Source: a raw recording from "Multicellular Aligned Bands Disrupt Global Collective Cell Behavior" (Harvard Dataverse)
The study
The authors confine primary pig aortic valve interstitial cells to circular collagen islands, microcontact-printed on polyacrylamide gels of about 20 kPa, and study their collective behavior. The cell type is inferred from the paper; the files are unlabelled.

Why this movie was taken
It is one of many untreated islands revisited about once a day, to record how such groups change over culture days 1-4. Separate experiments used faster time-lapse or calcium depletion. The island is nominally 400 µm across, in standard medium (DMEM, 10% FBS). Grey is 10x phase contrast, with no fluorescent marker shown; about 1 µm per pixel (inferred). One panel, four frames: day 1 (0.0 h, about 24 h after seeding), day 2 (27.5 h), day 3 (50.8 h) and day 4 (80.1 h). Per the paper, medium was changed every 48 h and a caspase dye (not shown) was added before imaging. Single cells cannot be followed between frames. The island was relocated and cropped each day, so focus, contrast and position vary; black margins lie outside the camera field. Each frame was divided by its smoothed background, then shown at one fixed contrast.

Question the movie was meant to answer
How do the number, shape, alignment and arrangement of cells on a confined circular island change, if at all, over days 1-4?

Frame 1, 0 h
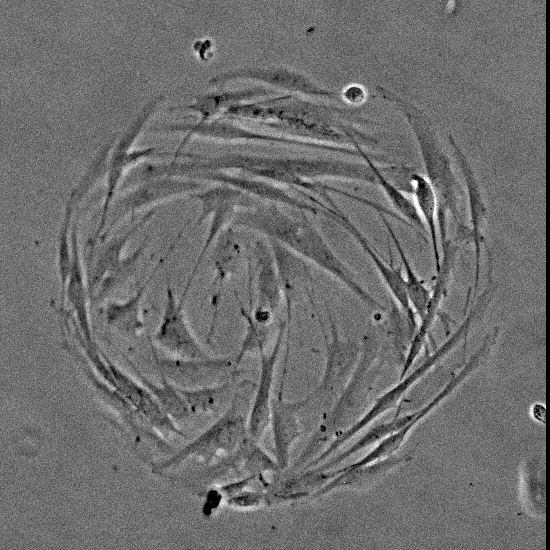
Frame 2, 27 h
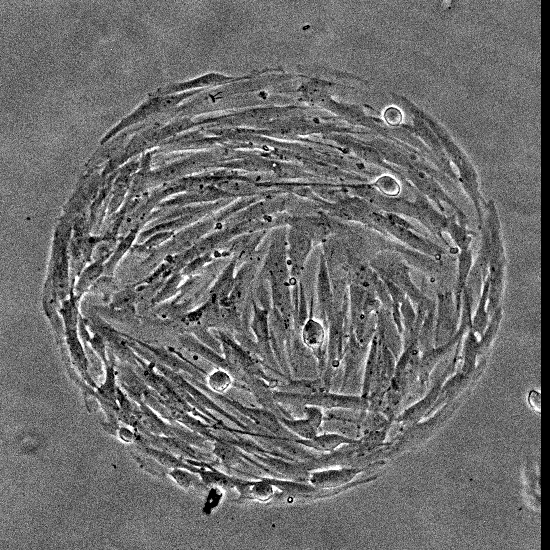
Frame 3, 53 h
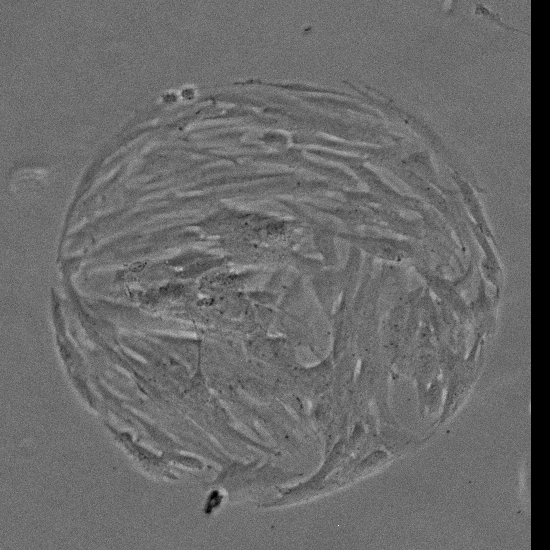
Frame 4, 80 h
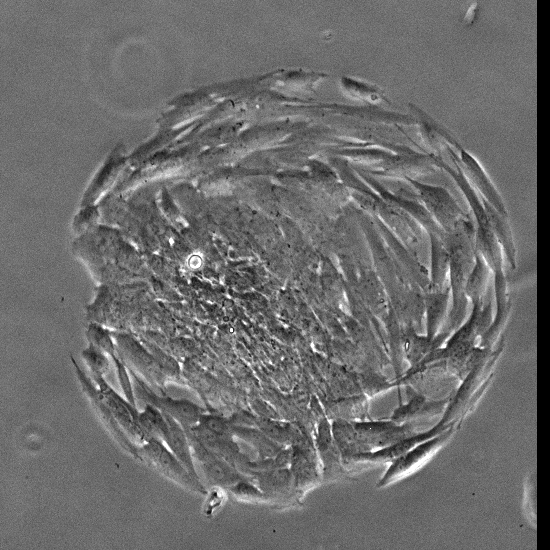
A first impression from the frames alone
The margin gives way roughly near both ends of the newly shared central axis. Seen: once the centre shares one oblique direction on day 4, the boundary is scalloped or indented at the left and upper left, and spaces and a notch open at the lower right and bottom. The upper-right margin, flanking the axis, stays smooth. Inference: an aligned contractile population pulls hardest along its own axis, so rim contacts near its ends would be loaded inward while the flanks are spared. The match is loose: the deepest scallops are directly left, not exactly on the axis. Cell loss could also open the lower-right spaces.

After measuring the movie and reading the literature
Edge notches only loosely match cell axis
On the last day a disc of heart-valve cells had real notches in its edge, but across four discs only 12 of 27 notches lay near the ends of the direction shared by the central cells, about what chance would give (9 of 27), so the idea that cells pull the rim in along that direction is not supported.

The decisive experiments, traction maps and myosin inhibition, cannot be run on these files, so no cause is shown for anything below.

By day 4 the cells in the middle of this island share one oblique direction: 129 degrees, order 0.77, stable to about 5 degrees, whereas day 3 had a weaker, nearly horizontal axis. The edge also changes. Where a tangential rim closed the left side on day 2, day 4 shows concave scallops 25 px inside the fitted circle; a second notch of 26 px opens at the bottom, and a smaller one upper left. The upper right is almost smooth.

The link between the two is loose at best. Edge deficit is 4.0 px near the axis poles, 6.1 px between and 3.6 px at the flanks. The left notch is 50 degrees off the axis, and the lower-right pole has an intact margin; the lower-right spaces are internal holes behind an unbroken rim strand. In its favour, two of the three deepest dents here lie within 30 degrees of the axis, and plain circle deviation favours the poles in three of four islands. But across four islands 12 of 27 dents lie within 30 degrees of the axis, against 9 by chance, and the pooled contrast (P 0.03) depends on threshold. At axis ends cells also meet the rim end-on, so a ragged edge there would need no directional pull (inference).

A local association does somewhat better. Seven of 10 deep dents, and 13 of 27 of all dents, sit where rim cells point outward on day 4 (3.1 and 8.7 expected). By day-3 orientation it is 14 of 27 (8.6 expected). In the main island the left notch lies at a convergence cusp visible since day 2. Against this, half the dents are at tangential rim, the relation is absent on the two earlier intervals (r -0.08 and -0.13), one of eight segmentation settings loses it, and it was found post hoc in one experiment. Sporadic edge loss remains a strong rival.

Background division and fixed contrast cannot make the notches, but they alter outlines between days, and re-cropping leaves registration uncertain by about 16 px. Daily frames cannot separate retraction from loss.

The source paper could not be opened; its record concerns aligned bands and traction. The nearest paper opened shows detached aligned fibroblast sheets contracting most along their director; smooth-muscle sheets also tear and retract. What remains new is only a small, mostly null map of notches against axis.

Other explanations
1. Pull along the shared day-4 axis draws in both rim ends (first reader), about 20%. For: circle-deviation contrast in main, 21-2 and 5-1; 2 of 3 deepest main dents within 30 deg; pooled hull P 0.03. Against: 12 of 27 dents near the axis against 9 expected; main cos2 0.01; one pole intact; pooled contrast threshold-sensitive. Confounded: at axis poles cells also meet the edge end-on (radiality about 0.7 against 0.1-0.2 at flanks in the three other islands).
2. Sporadic cell loss or detachment at the edge between visits, about 30%. For: intervals of 23-29 h, dents at many angles, half of them at tangential rim. Against: deep dents favour radial rim (7 of 10). No death marker is shown.
3. Contrast, focus, cropping or registration artefact, about 10% for the notches themselves: left and bottom notches are plain by eye with clean concave edges. Background division at fixed contrast cannot carve a 25 px notch, but it does change outline amplitude between days, and daily re-cropping defeats absolute displacement. Four frames a day apart cannot tell retraction from loss followed by regrowth.

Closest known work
Nearest opened: PMC13274700 (passages). Dense aligned NIH-3T3 sheets on ridged PDMS, cut free at the edge, contract more along the nematic director (0.70) than across it (0.49). Same: aligned fibroblast-like sheet, anisotropic contraction, pinned points. Differs: deliberate full detachment, imposed alignment, no circular island, no map of spontaneous rim notches against an axis. What is left as new is only that map, and here it is essentially null for the axis.
PMC10008632 (passages): contractility opens holes in smooth-muscle sheets, then retraction and tear-off. Differs: unconfined, no axis-edge test.
PMC4309897 (not opened, search text only): contractility at epithelial gap edges over non-adherent zones. Differs: epithelium, gap closure.
PMC8767198 (not opened, search text only): calculates spindle-cell alignment and defect positions in a disc and other shapes. Differs: no margin retraction.

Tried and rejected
Circle-deviation pole/flank means favoured the first reader in main, 21-2 and 5-1 (-8.5, -7.8, -14.0 px) and not in 6-1 (+4.1 px); they mix outline shape with centring error. Convex-hull deficit, which does not need a perfect circle, gave no contrast in main; over 12 settings main ranged -0.7 to +1.4 px (lowest rotation P 0.08), 6-1 and 21-2 changed sign, and 21-2 alone had P at or below 0.03 in 7 of 12. Pooled day-4 hull P 0.03; days 1-3 P 0.995, 0.69, 0.63. Rim-radiality on earlier intervals was negative. Registration by debris was inconsistent, so absolute displacement maps were abandoned. The method does find the visible notches in main and 5-1.

